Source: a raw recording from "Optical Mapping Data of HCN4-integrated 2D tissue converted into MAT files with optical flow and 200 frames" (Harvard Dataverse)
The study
High-speed optical mapping of cultured 2D cardiac tissue described as HCN4-integrated (HCN4 is a pacemaker channel). The project README lists neonatal rat ventricular cardiomyocytes and calcium imaging; both are inferred to apply here. The deposit covers 25 recordings with computed optical flow, which is not shown.

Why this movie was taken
It is one of many recordings and was not chosen for what it shows; it may be uneventful. Most recordings with the same file-name code (here 2, undocumented, perhaps dish or camera position) appear to be repeats of one tissue. Grey is the authors' normalised signal: brighter means higher intracellular calcium (inferred), not anatomy or single cells. Dark grey can be resting tissue or no tissue. The baseline was removed, apparently by a temporal high-pass filter, so darkening after a bright phase and slow recovery can be artefacts. The README lists a 3 x 3 pixel spatial filter. There are 300 frames, each the mean of two stored frames (201-800 of 4,000); 164 x 164 px enlarged 2x; fixed contrast -0.4 to 1.1. Frame rate, pixel size, indicator, HCN4 cell location and any pacing or drug are unknown.

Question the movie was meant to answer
None is stated; a neutral one is whether, where and how the calcium signal changes across the field over time.

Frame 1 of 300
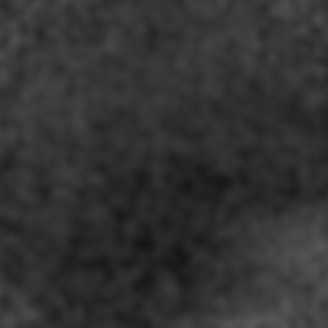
This culture is a sheet of cardiomyocytes, probably neonatal rat ventricular cells, that normally works as one electrical unit. In such cells an action potential opens L-type calcium channels, and the entering calcium triggers further release from the sarcoplasmic reticulum through ryanodine receptors. Cytosolic calcium jumps, drives contraction, then falls as SERCA and the sodium-calcium exchanger clear it. Gap junctions pass the depolarisation on, so each beat usually crosses the sheet as a calcium wave. HCN4 carries an inward current activated by hyperpolarisation, which can push resting cells toward threshold and make them pacemakers, though where it is expressed here is unknown. The recording can show whether beats occur, where they enter the field and how they spread.

At this moment most of the sheet appears to be between beats: the calcium signal is low nearly everywhere, with no bright front. A broad area at one corner sits slightly higher than the darker centre, perhaps because those cells are recovering later from a previous beat or just starting a rise; baseline filtering could also produce this gradient, and one frame cannot decide. The fine mottling is probably mostly noise smoothed by the spatial filter, so I would not read it as single cells or local calcium release.

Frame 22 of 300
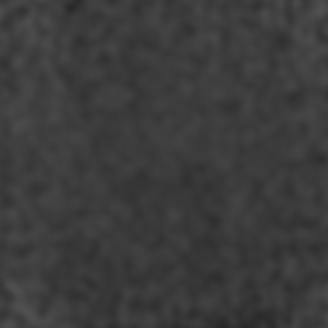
The sheet is finishing a beat and settling into diastole. In the corner that was slightly raised, the cells lose their extra calcium signal within the first few frames, so those cells were relaxing late from an earlier beat, not starting a new one. The lowest signal follows, shifting from the centre toward that same corner and its adjoining edge before fading. This order suggests that the earlier wave reached the corner last, although its front passed before the recording began, and regional differences in calcium removal could contribute. SERCA and the sodium-calcium exchanger are probably doing the clearing.

The signal then climbs slowly to a nearly even level across the field. That rise has no front, and baseline filtering can produce just such an undershoot and recovery, so I would not read it as diastolic calcium build-up or HCN4-driven pacemaking. No new beat has appeared, and the sheet looks quiescent.

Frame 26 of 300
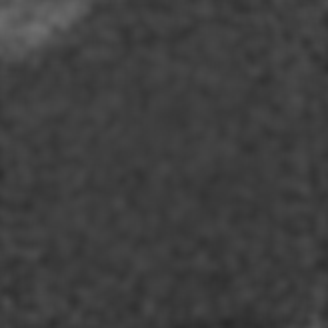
A new beat has reached the sheet, ending the quiet interval. Cells in one corner are starting their calcium upstroke: a faint rise at the very edge one frame earlier is now a clear patch cutting diagonally across the corner, while the rest of the tissue stays at rest. The jump from near baseline within about two frames contrasts with the slow, frontless drift before it. It fits depolarisation opening L-type channels and triggering sarcoplasmic reticulum release, with gap junctions probably recruiting the neighbours. The patch is still only moderately bright. These cells may be early in their transient, but the field's corners are also noisier at rest than its centre, so the signal may simply be recorded weakly there.

The beat starts far from the edge where the low signal lingered longest, which would fit the earlier wave having run a similar course, though that is a guess. Because the signal first shows at the field's border, its source could lie at the corner or outside the view; an HCN4-driven pacemaker, external pacing and a circulating wave all remain possible.

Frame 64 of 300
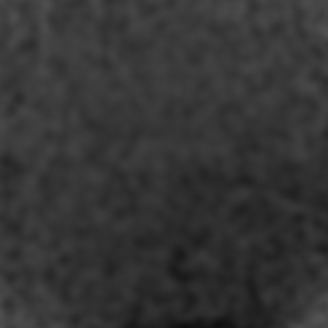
The sheet has conducted one complete beat and is relaxing again. The calcium wave crossed from the corner where it entered to the opposite one as a narrow diagonal band, each region rising abruptly and fading within roughly a dozen frames. Gap-junction current probably excited resting cells ahead, while refractory cells behind kept the wave one-way. The nearly straight front suggests a source outside the view rather than a point pacemaker within it, but cannot separate HCN4-driven firing from pacing or re-entry.

Conduction was uneven near one side: the front bent and lagged, leaving a notch of resting cells between two arms, which fired about three frames after the neighbouring main front. Weaker coupling, lower excitability or changed cell alignment could cause this. The tissue at the far corner was the last to fire, with active cells curving round a resting pocket before it too gave a full calcium upstroke at about frame 52. I see no wave turning back.

The lowest signal now lies toward that far corner and its adjoining edge, supporting the guess that the previous beat took a similar route; filter undershoot probably deepens it.

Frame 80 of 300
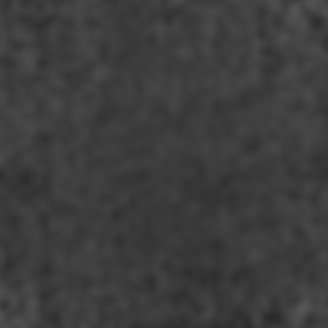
The sheet is in diastole, and no region starts a new calcium upstroke. The cells near the far corner and its adjoining edge, which the last wave reached late, still held the lowest signal at first. They then drift back up over roughly a dozen frames until the field is nearly even. This rise is slow, has no front and happens where the beat ended, so it is probably mostly the filter's undershoot fading rather than calcium building up or an HCN4-driven depolarisation.

The sequence repeats the one before the last beat, when the same side was last to recover. That strengthens the case for two similar routes. During such a pause, cardiomyocytes generally regain sodium- and calcium-channel availability and recover their ability to release stored calcium, so the tissue is probably excitable again. If the rhythm is regular, another wave should enter soon, but one full beat cannot establish that.

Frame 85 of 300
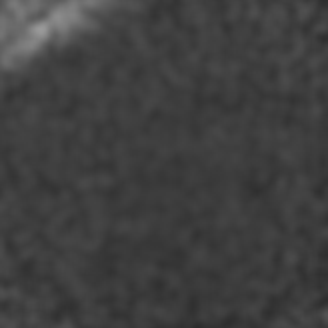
The sheet starts its next beat in the same corner as the last one, so the expected wave has arrived. The corner cells begin their calcium upstroke faintly at frame 84, and one frame later the active region reaches well into the field behind a diagonal front, while the tissue ahead stays at rest. That abrupt spread fits gap-junction current bringing rested neighbours to threshold, followed by L-type calcium entry and sarcoplasmic reticulum release.

The last beat first showed here at frame 25, a 59-frame difference, but the corner signal at frame 84 already matches or exceeds that at frame 26, so the true interval is nearer 58 to 59 frames. The residual signal of the beat before the recording fits a similar spacing, but only this one interval is measured directly. A shared entry corner and front angle suggest a stable source at or beyond that corner. The corner's cells show no slow ramp above the noise before the upstroke, which suggests a wave arriving from outside, although calcium would not reveal HCN4-driven depolarisation below threshold. Pacing and re-entry outside the view also remain possible.

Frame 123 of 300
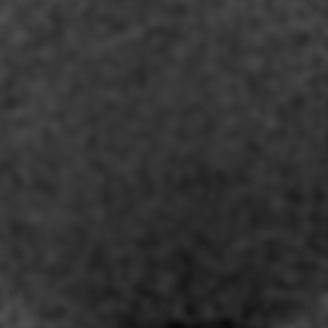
The sheet has conducted a second full beat along nearly the same path and is relaxing again. The calcium front runs diagonally from the entry corner toward the opposite one, crossing most of the field in about 25 frames. It is not quite steady: it slows by about a third after leaving the entry corner and then holds its pace across the middle. Cells just behind the front have the highest calcium, and those it passed earlier have fallen to or below baseline, partly through filter undershoot. This fits regenerative conduction: each newly excited cell probably supplies fresh gap-junction current.

The front bends at one side again, leaving resting cells between the main front and an arm along the border; at frame 110 a pocket near the far corner is only beginning to fire. It gives a full calcium upstroke by frame 112, so activation there is late but not blocked. Because the distortion resembles the last beat's, a fixed tissue feature, such as poor coupling or altered cell alignment, becomes more likely than a chance event, although repeated incomplete recovery remains possible. By frame 123 no wave is visible turning back.

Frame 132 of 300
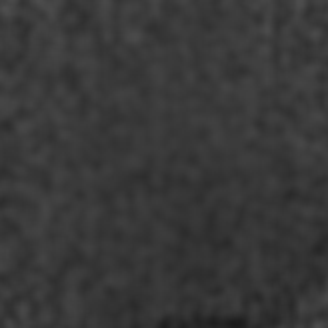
The sheet is back in diastole, and no region shows a new calcium upstroke. The tissue toward the far corner, where the last wave arrived late, begins with the lowest signal and drifts up over about nine frames until most of the field is nearly even. This gradual, frontless recovery again looks mainly like fading filter undershoot, so it says little about resting calcium or HCN4 current.

A short strip along the border next to the far corner remains lowest at frame 132. That strip had one of the largest calcium signals of the last beat and fired slightly before the far corner, so its low signal probably reflects a proportionally deeper undershoot rather than later relaxation. The far corner itself looks slightly raised through about frame 127, but its signal is already at or below its own resting level. It stands out because its weak transient leaves little undershoot beside more deeply undershooting neighbours, so it is neither late relaxation nor a new focus.

Meanwhile, the entry corner has probably regained excitability. If the 58- to 59-frame interval holds, the next wave should appear there at about frames 142 to 143, a direct test of regularity.

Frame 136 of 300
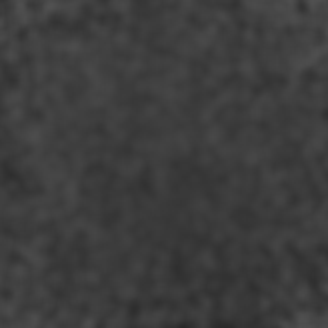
The sheet stays in diastole, and no region starts a calcium upstroke. The border strip next to the far corner, the last tissue to stay low, rises most of the way to the level of its surroundings, while the rest of the field drifts up only slightly and without a front. This is probably the tail of the filter undershoot, so it gives no evidence of calcium loading or HCN4-driven depolarisation.

The far corner still looks marginally raised in some of these frames. The patch neither grows nor recruits neighbours, and its signal stays within the noise of its resting level, which favours edge noise beside undershooting tissue over a new focus.

The entry corner is still quiet 52 frames after its last upstroke. That is consistent with the 58- to 59-frame interval but does not yet test it, since the next wave is not due until about frames 142 to 143.

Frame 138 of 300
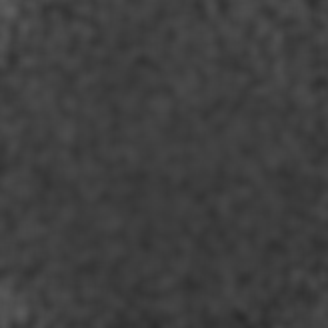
The sheet remains in diastole, and no region shows a definite calcium upstroke. Most of the tissue stays nearly even, with only shifting mottling, and the low strip along the border near the far corner has now almost blended into its surroundings. The filter undershoot from the last beat has probably nearly gone.

Two corners along one side of the sheet look slightly raised, one in frames 137 and 138 and the other most clearly in 138. Neither has a front or recruits neighbouring cells, and both are about as weak as the earlier edge flicker, so noise is the likelier reading. A faint signal at the border did precede the earlier beats, so an early upstroke cannot be excluded until the next frames.

Frame 138 is 54 frames after the last upstroke first appeared. The predicted 58- to 59-frame interval therefore remains untested, and continued quiet is what it would expect.

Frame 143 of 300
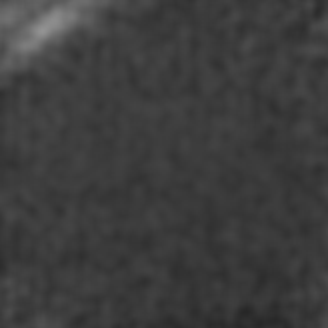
The sheet starts its third recorded beat, and the prediction holds. The entry-corner cells show at most a faint calcium rise at frame 142. By frame 143 they form a clear diagonal band, while the tissue ahead stays at rest. Depolarisation has probably reached these rested cells, opening L-type channels and triggering sarcoplasmic reticulum release.

The first faint signs of the three beats, at frames 25, 84 and 142, give intervals of 59 and 58 frames, equal within the one-frame uncertainty of judging onset. Such regularity, with the same entry side and front angle, argues against randomly placed ectopic firing. It fits a steady HCN4-driven pacemaker, external pacing or a stable re-entrant circuit outside the view, and timing alone cannot separate them. The front again appears already extended rather than growing from a spot, which favours a wave arriving from beyond the corner.

The slight corner brightening at frame 138 faded without spreading, so it was probably noise rather than an early upstroke.

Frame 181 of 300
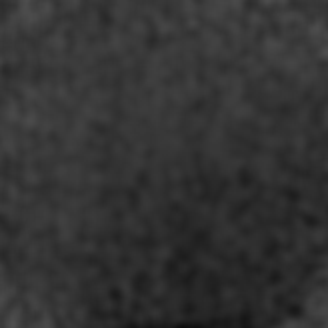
The sheet has conducted its third full beat along the same route and is back in early diastole. The calcium front again runs from the entry corner toward the opposite one, and the cells behind it drop below baseline within about a dozen frames, partly through filter undershoot. By frame 181 only the low signal on the far side remains, where the beat ended.

The front breaks its straight line near the same side as before. At frame 162 resting cells sit between the leading main front and a lagging arm along the border, and at frame 168 active tissue curves around a pocket near the far corner. The pocket then gives a full calcium upstroke by about frame 170, the last tissue in view to fire, probably recruited from its margins.

Three similar distortions, each with the same delay to within a fraction of a frame, favour a fixed feature, such as weak coupling or altered cell alignment, and argue against beat-to-beat alternation. Incomplete recovery could still recur identically at a steady rate. The late pocket launches no visible returning wave, perhaps because its neighbours are still refractory. The next onset is due near frame 200.

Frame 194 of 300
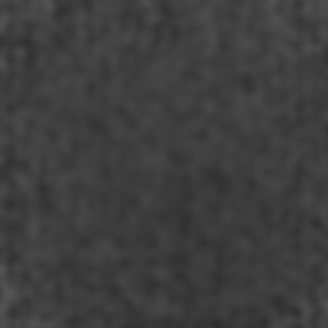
The sheet is passing through its third recorded diastole, and no region starts a new calcium upstroke. The tissue toward the far corner, where the beat ended, still holds the lowest signal at frame 181. It drifts up without a front, mostly by about frame 190, and only a remnant along the border is visible at frame 192. This recovery falls 39 to 48 frames after the beat's onset, as it did after the second beat. Such repeatability fits a steady rhythm with little change between beats, but a filter undershoot would repeat in the same way, so it says little about SERCA, resting calcium or HCN4 current.

The far corner again looks slightly raised until about frame 187, at a similar phase to last time. Its signal is nevertheless at or below its own resting level. The corner's calcium signal was only about a third as large as that of the tissue just inside it, so it undershoots less and merely looks raised beside darker neighbours; late relaxation is not needed to explain it. Another corner is faintly raised in the same way.

The rested tissue has probably regained excitability. At 52 frames after the last onset, continued quiet agrees with a next beat near frame 200.

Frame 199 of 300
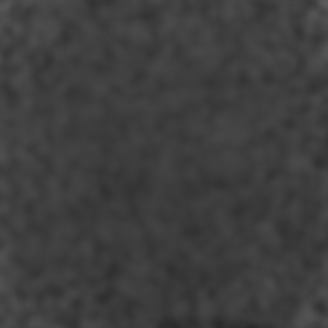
The sheet stays in diastole, and no region starts a definite calcium upstroke. Its signal remains nearly even, so the cells are probably rested and excitable, waiting for the next wave rather than generating a beat within the view. Corners along the border look slightly raised in some frames, including 199, but none develops a front or recruits neighbours. This is no stronger than the earlier edge flicker, although a very faint first sign of the next wave cannot be excluded in a single frame.

A thin low strip persists along part of one border even now, late in the cycle. These cells gave one of the largest calcium signals of the beat and the deepest dip after it, so a larger filter undershoot that has not fully faded is the likeliest reason, rather than slower calcium handling.

Frame 199 is 57 frames after the last onset, so the quiet still agrees with the 58 to 59-frame rhythm. The next wave is due at about frames 200 to 201. The absence of a gradual calcium rise does not rule out HCN4-driven depolarisation below threshold.

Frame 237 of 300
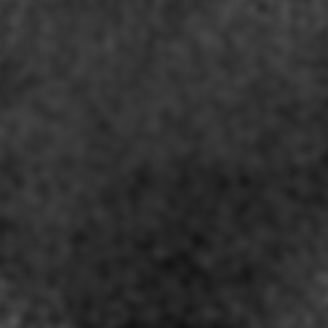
The sheet has conducted a fourth full beat by the same route and is back in early diastole. The entry corner's cells show a faint calcium rise at frame 200 and a clear one at 201, on the predicted frames, and the front is well inside the field by 205. At the pace seen from 205 to 218, a wave beginning in the corner would need about 10 frames to get this far, yet it took about five. The corner cells therefore probably either conduct faster or are excited nearly together by a broad wave or stimulus from outside.

The front splits again near the same side: a notch of resting cells at frame 218 has activated by 224, while another pocket nearer the far corner still rests, then gives its own full upstroke at about 227 to 228. A fourth delay of this kind strengthens the case for a fixed conduction defect, and no wave visibly turns back. The low signal left by 237 is probably partly filter undershoot.

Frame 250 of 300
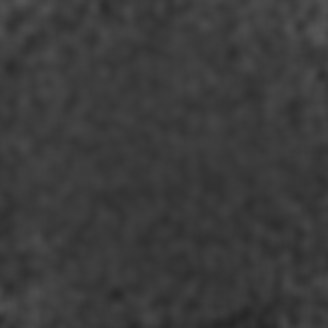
The sheet is in its fourth recorded diastole, and no region starts a new calcium upstroke. The lowest signal moves from the centre and adjoining edge at frame 237 toward the far corner by about 243 to 246. By 248 the field is nearly even, apart from a thin low strip on the border there. The minimum follows the beat's path, so each region seems to recover at a fairly fixed delay after its own activation. The dip is also close to a fixed fraction of each region's calcium transient, about 15 to 20 per cent across the main field, as a filter undershoot would give. Ordered relaxation through SERCA and the sodium-calcium exchanger could lie beneath it, but the signal cannot separate them.

The far corner again looks slightly raised, until about frame 243, without recruiting neighbours. Its signal is at or below its own resting level, so it stands out only because its weak transient leaves a shallower dip than its neighbours have; another corner does the same.

Recovery is nearly complete about 48 frames after the onset at frame 200, as in earlier cycles. If the rhythm holds, the next wave is due at about frames 258 to 259.

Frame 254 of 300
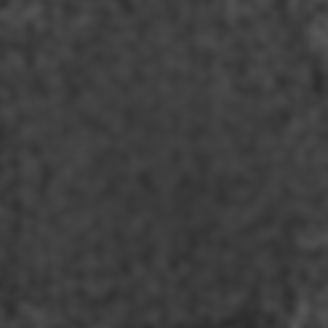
The sheet stays in diastole, and no region starts a calcium upstroke. Most cells hold a nearly even signal, so the tissue is probably rested and excitable, waiting for the next wave. Small patches near the borders brighten and darken between frames. One close to a corner off the wave's main path is raised at frame 250, low at 252 and raised again at 254, without recruiting neighbours. Calcium release in coupled, excitable cells would be expected to spread or at least decay smoothly, so this is probably noise, which is stronger near the edges. It also makes single-frame corner brightening poor evidence for a local pacemaker.

The low strip along the border beside the far corner persists weakly, as it did late in the previous cycle. Since that strip has one of the largest transients and the deepest dip, lingering filter undershoot is a likelier reason than slow calcium handling.

At about 54 frames after the last onset, this quiet agrees with the rhythm but does not yet test the prediction for frames 258 to 259.

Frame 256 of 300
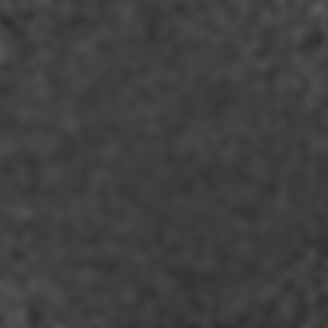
The sheet remains in diastole, with no definite calcium upstroke, and its cells are probably excitable and waiting for the next wave. The signal stays nearly even across the tissue.

The patch near the corner off the wave's path, raised at frame 254, shrinks at 255, and tissue beside it is low by 256. A real transient here takes roughly a dozen frames to fade and normally recruits its neighbours, so this supports the noise reading. Other borders are faintly raised at 256, but they form no front, and single-frame brightening there has misled before.

The low strip on the border beside the far corner has weakened further, as a fading filter undershoot would.

At about 56 frames after the last onset, the quiet still fits a next wave at frames 258 to 259. It does not separate a distant HCN4-driven pacemaker from pacing or re-entry.

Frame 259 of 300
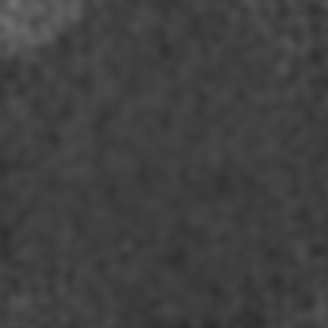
The sheet starts its fifth recorded beat, on schedule. The entry corner shows no distinct rise at frame 257 and at most a small faint spot at 258. By 259, cells across the whole corner have begun a weak calcium upstroke behind an oblique front, while the tissue ahead stays at rest. Unlike the recent edge flicker, this rise is broad and bounded by a front, so depolarisation has probably reached these cells and triggered L-type calcium entry and sarcoplasmic reticulum release.

Taking 258 as the first sign, the onsets at frames 142, 200 and 258 are 58 frames apart each time. The rhythm has therefore hardly changed across the recording. The patch covers the corner within one or two frames, which again favours a broad wave or stimulus arriving from outside over slow growth from a local focus, but a distant HCN4-driven pacemaker, pacing and re-entry all still fit.

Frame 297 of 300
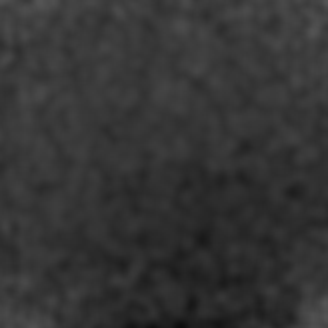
The sheet has conducted its fifth beat by the same route and is back in early diastole, with the lowest signal again over the tissue activated last. By frame 265 the calcium front has moved a long way from the entry corner, then slows by about a third. This supports the suggestion from the fourth beat that the corner cells conduct faster or are excited nearly together from outside.

The front breaks near the same side: at frame 278 resting cells separate the main front from an arm along the border, and at 284 a pocket near the far corner is still unexcited. The pocket then gives a full calcium upstroke by about frame 286, so it is recruited late, probably from the surrounding active tissue, and not blocked. Repetition on all five beats favours a fixed defect in coupling, excitability or alignment, although incomplete recovery could recur identically. No wave visibly turns back, so the pause probably ends with another incoming wave, due near frame 316, after the recording stops.

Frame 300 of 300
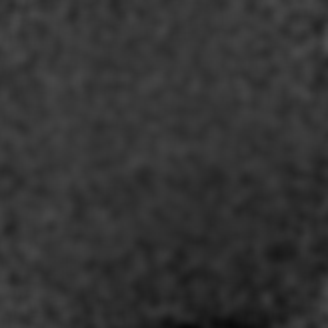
The sheet ends the recording in its fifth diastole, and no region starts a new calcium upstroke. The lowest signal shifts slightly, from the tissue between the centre and the adjoining edge toward the far corner and the border beside it. The earlier-activated tissue is already nearly even. This follows the beat's path as in previous cycles, so it is probably filter undershoot fading, perhaps with ordered calcium clearance beneath it. The far corner's slight rise shrinks to a trace by frame 300, 42 frames after onset. It is mostly a contrast effect: the corner's weak transient undershoots less than the tissue beside it, as at another corner, so it is not good evidence for late relaxation.

Over the whole recording, the tissue conducts five one-way beats about 58 frames apart, with the same side delayed each time. That shows reliable conduction past a probably fixed defect. The source appears to lie at or beyond the edge of the view, so HCN4-driven pacemaking, pacing and re-entry remain unresolved.

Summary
The sheet, probably neonatal rat ventricular cardiomyocytes, behaves as one excitable unit. In such tissue, gap-junction current depolarises resting neighbours, L-type calcium entry triggers sarcoplasmic reticulum release, and SERCA and the sodium-calcium exchanger then clear the calcium. Frame 1 catches the end of an earlier beat. Five more follow, first detected at frames 25, 84, 142, 200 and 258; measured across the whole field they are 58.1 to 58.5 frames apart. Each calcium wave enters at the same corner and crosses most of the field in about 25 frames, and each region's signal fades within about a dozen. The front breaks near the same side every time, where a notch of cells fires about three frames after the neighbouring front, and a pocket near the far corner fires last, with a full upstroke. No wave visibly turns back, probably because the tissue behind is refractory. Between beats the sheet is quiet. The dip after each wave is close to a fixed fraction of the local transient, so it is probably mostly filter undershoot, and the recording ends in that phase.

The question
The movie clearly answers whether, where and how the signal changes at tissue scale: it rises and falls as a regular one-way wave, from the same corner toward the opposite one. Frames 25–26, 84–85, 142–143, 200–201 and 258–259 show entry; 162–170, 205–228 and 265–286 show the crossing and the uneven front; 250–256 show the quiet interval. Why it changes is answered only partly. The source appears to lie at or beyond the entry corner, so HCN4-driven pacemaking, external pacing and re-entry all still fit. Without frame rate or pixel size, beat rate and conduction speed cannot be given in physical units, and filtering obscures true diastolic calcium. All four corners give weak, noisy signals outside a roughly circular area, so faint brightening there is poor evidence for a focus.

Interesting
1. The same side lags on all five beats, by the same amount to within a fraction of a frame. Weak coupling, low excitability or altered cell alignment could cause this. In another recording of what appears to be the same tissue, with beats about 37 frames apart, the lag is only slightly longer (about 3.5 frames) and the whole wave is slower too, which argues against incomplete recovery. In a third (recording 1230), one wave partly enters from a neighbouring corner and the same cells fire in sequence without a clear notch, so the delay may depend on direction, as alignment or front shape would make it. I am confident of the repetition, but not of the cause. Connexin-43 and actin staining of the same dish could show coupling and alignment.

2. The entry corner activates within a few frames, and the front then slows by about a third, on every beat. The corner cells may conduct faster or be excited nearly together from outside. I am confident of the slowing and unsure of the reason. Activation maps from the unaveraged frames and a wider view would test it.

3. The cycle length varies by less than half a frame, with no obvious alternation in the wave's path, which suggests a stable driver. The same corner also leads in the other recordings of this tissue, at about 36 to 38 frames or at about 60 with an abrupt step to 51. In recording 1230, waves from this corner progressively take over from a competing one. Such steps and capture fit external pacing near the corner especially well, but do not prove it. Checking the pacing records, testing whether single stimuli reset the rhythm, and wider mapping would help. Applying ivabradine, which slowed HCN4-overexpressing stem-cell cardiomyocytes in other work (PMC4575154), with unpaced controls lacking HCN4, would also help separate the candidates.

